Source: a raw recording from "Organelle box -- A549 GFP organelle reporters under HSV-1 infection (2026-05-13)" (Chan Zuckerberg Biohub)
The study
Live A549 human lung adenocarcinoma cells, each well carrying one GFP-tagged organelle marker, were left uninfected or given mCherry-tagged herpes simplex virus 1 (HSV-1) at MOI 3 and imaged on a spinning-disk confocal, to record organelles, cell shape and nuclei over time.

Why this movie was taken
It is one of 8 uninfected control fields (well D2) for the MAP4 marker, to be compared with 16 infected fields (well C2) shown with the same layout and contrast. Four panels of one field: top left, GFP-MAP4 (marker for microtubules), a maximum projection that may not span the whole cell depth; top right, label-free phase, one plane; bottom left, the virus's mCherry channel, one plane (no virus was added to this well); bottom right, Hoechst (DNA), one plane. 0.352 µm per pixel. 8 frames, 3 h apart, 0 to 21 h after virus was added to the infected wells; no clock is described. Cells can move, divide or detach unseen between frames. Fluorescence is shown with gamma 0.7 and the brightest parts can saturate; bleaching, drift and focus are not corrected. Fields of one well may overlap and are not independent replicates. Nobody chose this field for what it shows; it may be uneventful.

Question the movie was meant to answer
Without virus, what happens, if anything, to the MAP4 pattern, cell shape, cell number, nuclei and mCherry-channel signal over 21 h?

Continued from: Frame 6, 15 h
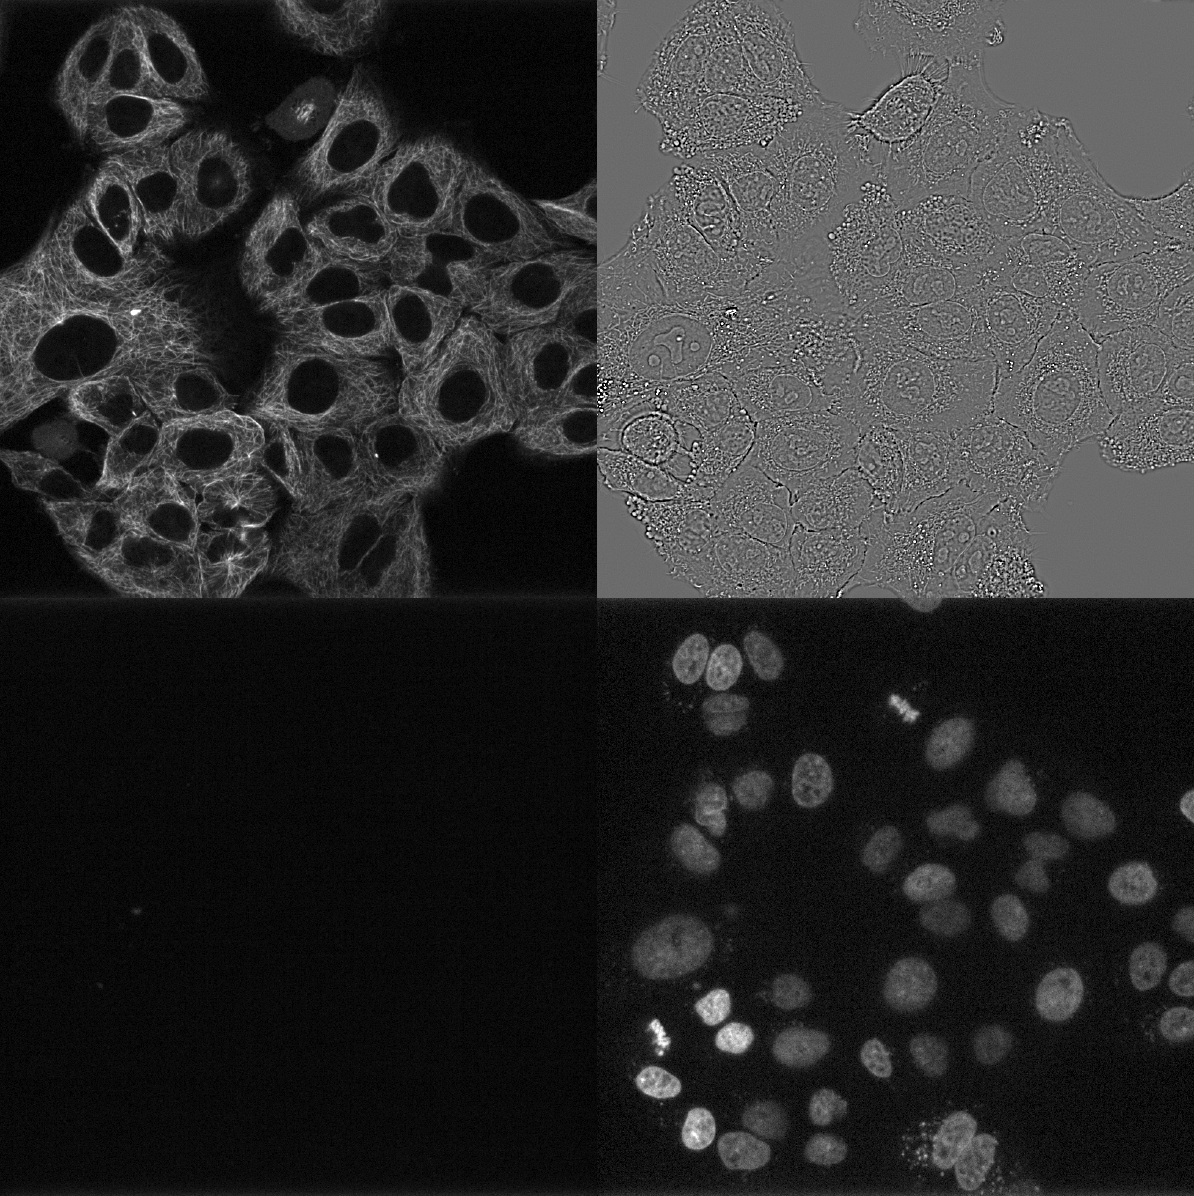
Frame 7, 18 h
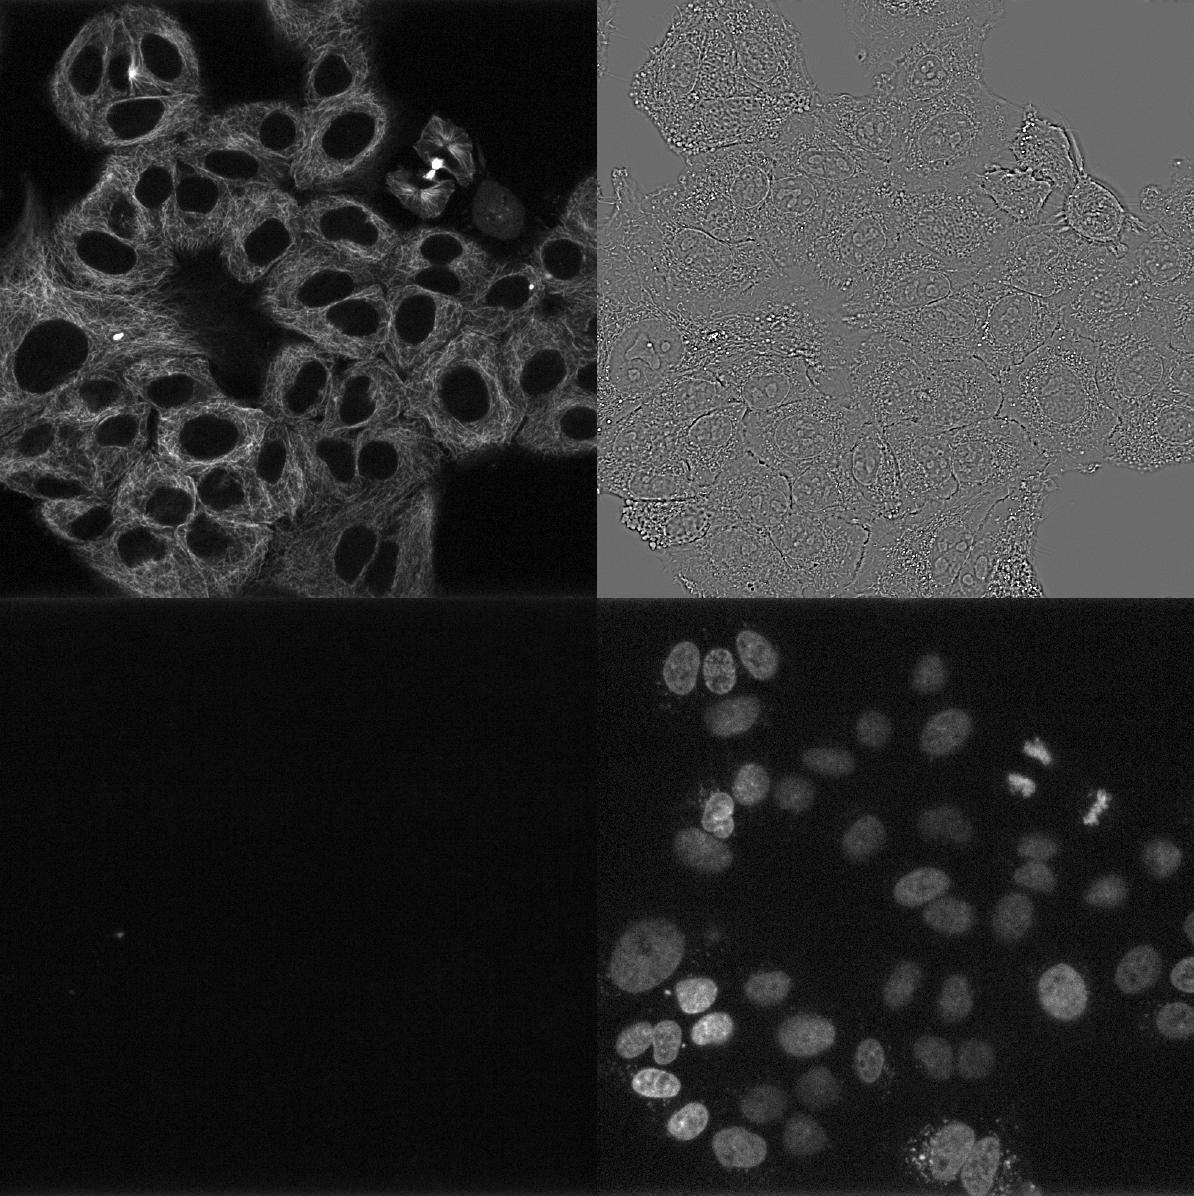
The burst of division continues, and the cells caught in mitosis at 15 h have re-entered interphase. The metaphase cell below the large cell has become two adjacent nuclei under a rebuilt MAP4 mesh, and the upper one has probably yielded two of the small nuclei now near its position. The late-cytokinesis pair is also back to an interphase mesh. Three more big nuclei, one central, one above the large cell and one near the right free edge, each became two smaller ones within the interval; bright MAP4 dots between the right-hand pair are probably midbody remnants.

Along the right free edge, two interphase neighbours have entered mitosis. One is in telophase: its condensed chromosome sets sit within MAP4 fans, joined by intense, closely packed midzone bundles. The other is a rounded metaphase cell with retraction fibres and diffuse MAP4. A third cell in the upper cluster is probably in prophase, its chromatin newly mottled beside a bright MAP4 aster.

The bottom pair is again split by a MAP4 band, and a phase line continues past the nuclei toward the upper margin, as between the new daughters just above; two cells now look likelier than one. Both mCherry-channel specks again moved with the large cell; no virus-like signal appears.

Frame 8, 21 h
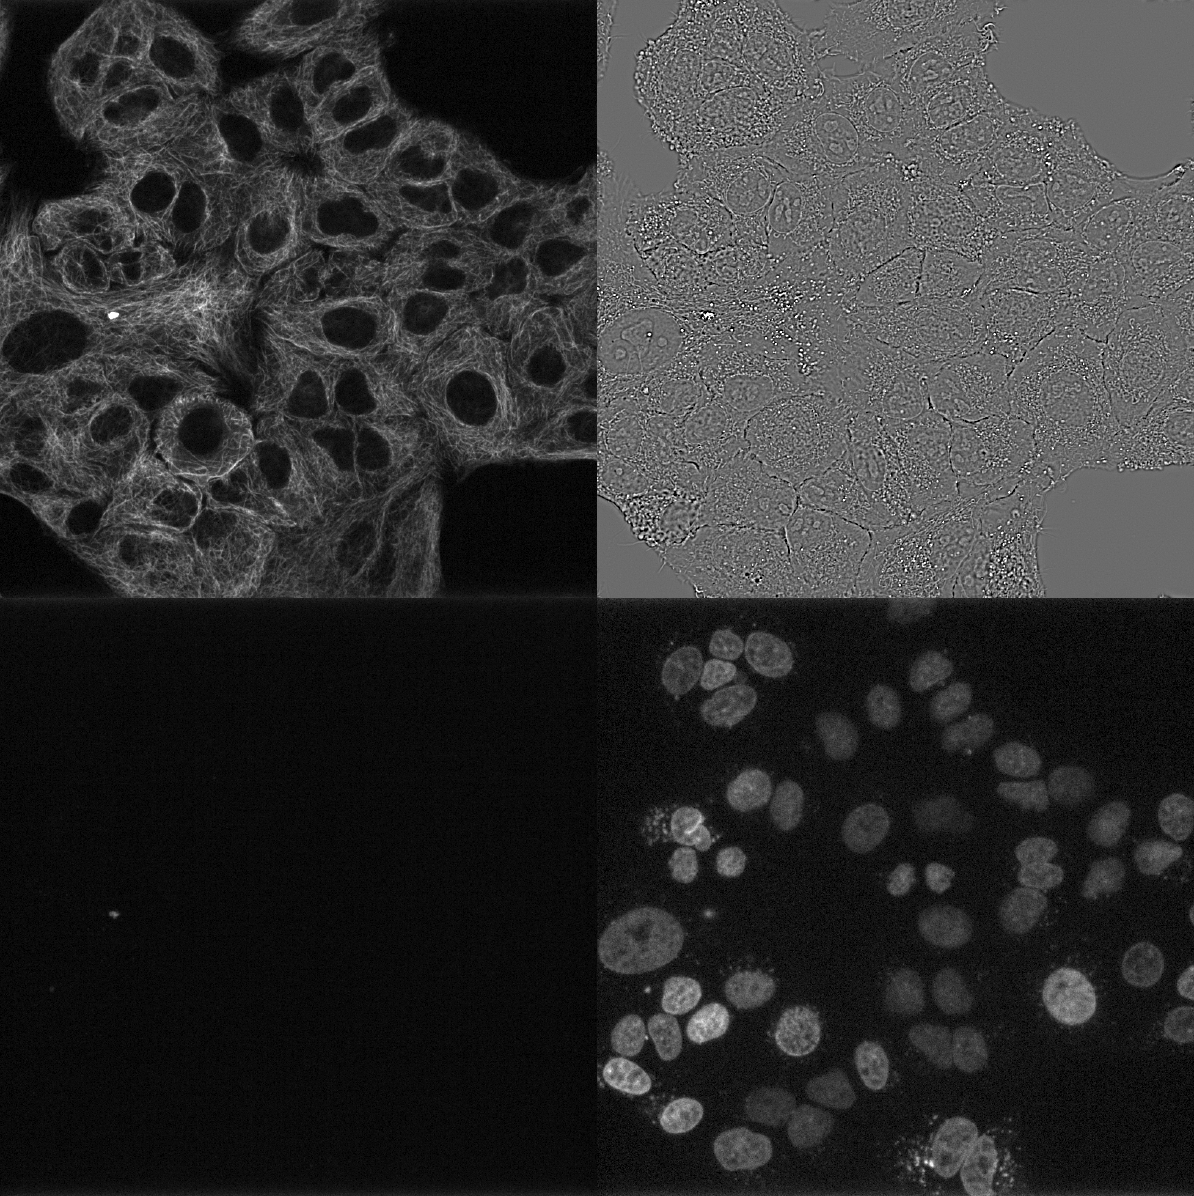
The uninfected cells finish as a denser, still proliferating sheet. All three mitotic cells at 18 h have exited: the telophase and metaphase neighbours at the right free edge are now interphase nuclei in spread cells with rebuilt MAP4 meshes, and the mottled nucleus in the upper cluster has become two smaller ones, supporting prophase. Three more nuclei, centrally, beside the bright bilobed one and at the upper edge, were each replaced by a small pair; new phase boundaries separate the central and the upper daughters. Below the large cell, one cell has rounded up, with mottled chromatin and coarser, ring-like MAP4, so it is probably entering prophase.

Filaments now fill much of the dim central gap, probably through the large cell's spreading, though filaments newly covering many nuclei suggest a depth shift too. Between the bottom nuclei, one MAP4 band runs on to the upper margin, favouring two apposed cells over a binucleate one. Hoechst specks are conspicuous around several interphase nuclei, including the bilobed one, which had some from the start, so stained vesicles may explain them. The network persists through repeated mitoses, and no virus-like mCherry signal appeared over 21 h.

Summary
These A549 cells keep an interphase microtubule network through growth, and rebuild it after each mitosis. At 0 h, MAP4 marks curving filaments around dark nuclei in several islands. Cells replace this mesh with a spindle or radial arrays, separate their chromosomes and return to interphase, often between frames. Examples are the telophase pair at 3 h, two metaphases and a late-cytokinesis pair at 15 h, and telophase, metaphase and probable prophase cells at 18 h. All those 15 and 18 h cells had exited, or probably exited, by the next frame. MAP4 becomes diffuse around the metaphase spindle, consistent with phosphorylation detaching it from microtubules (PMC6743305). Divisions cluster late: of about 19 traced by eye, roughly 14 appear from 15 h on. Spreading and division join the islands into a denser sheet by 21 h. One giant cell spreads and migrates without dividing in any frame. The bottom-edge cell passes through a flat mitosis at 6 h, shares its DNA about equally, and leaves two nuclei pressed together from 9 h.

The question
The movie answers it clearly for this field. Without virus, the MAP4 network persists, with conspicuous reorganisation mainly in dividing cells (3, 6, 15, 18 h). By a rough count, visible nuclei rise from about 36 to 55 (0 and 21 h); the traced divisions explain most of this. Cells spread and islands merge; rounding accompanies mitosis. A fuzzy DNA mass that vanishes by 3 h may be one dying cell, but no death is proven. Most nuclei remain smooth, with some lobed or paired exceptions. The mCherry channel stays at background in every frame, with only one or two specks, both matching MAP4-channel spots. Two other uninfected fields of this well are equally flat, whereas in one infected field the mean displayed mCherry level rises clearly from 6 h, to about seven times its starting level by 21 h. The answer is partial for finer MAP4 changes, because sampled depth seems to shift, and fields of one well are not independent replicates.

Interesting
1. The bottom-edge pair may have completed cytokinesis or may be binucleate. A cleft at 6 h, a phase seam at 9 h and a MAP4 band reaching the margin by 21 h favour two apposed daughters, and an undisputed sister pair nearby looks alike at 18 h. Confidence is moderate, because no membrane is labelled. Membrane labelling with faster z-stacks would test it.

2. The giant cell keeps one oversized nucleus, about three times the median nuclear area, and moves while its neighbours divide, so it may be polyploid and arrested. The size and movement are clear; arrest is a guess, since 21 h may be shorter than its cycle. DNA-content measurement, a FUCCI reporter and longer tracking would test it.

3. Hoechst specks lie beside the bottom cell and the bilobed nucleus from 0 h, before the bottom cell divides, and become conspicuous around other interphase nuclei. They also appear around nuclei in other uninfected fields of this well, so they are not peculiar to that division. They may be dye held in lysosomes, cytoplasmic DNA or engulfed debris. The specks are clear, their identity is not. LysoTracker, anti-DNA and cGAS staining, with a Hoechst-free control, would distinguish these.

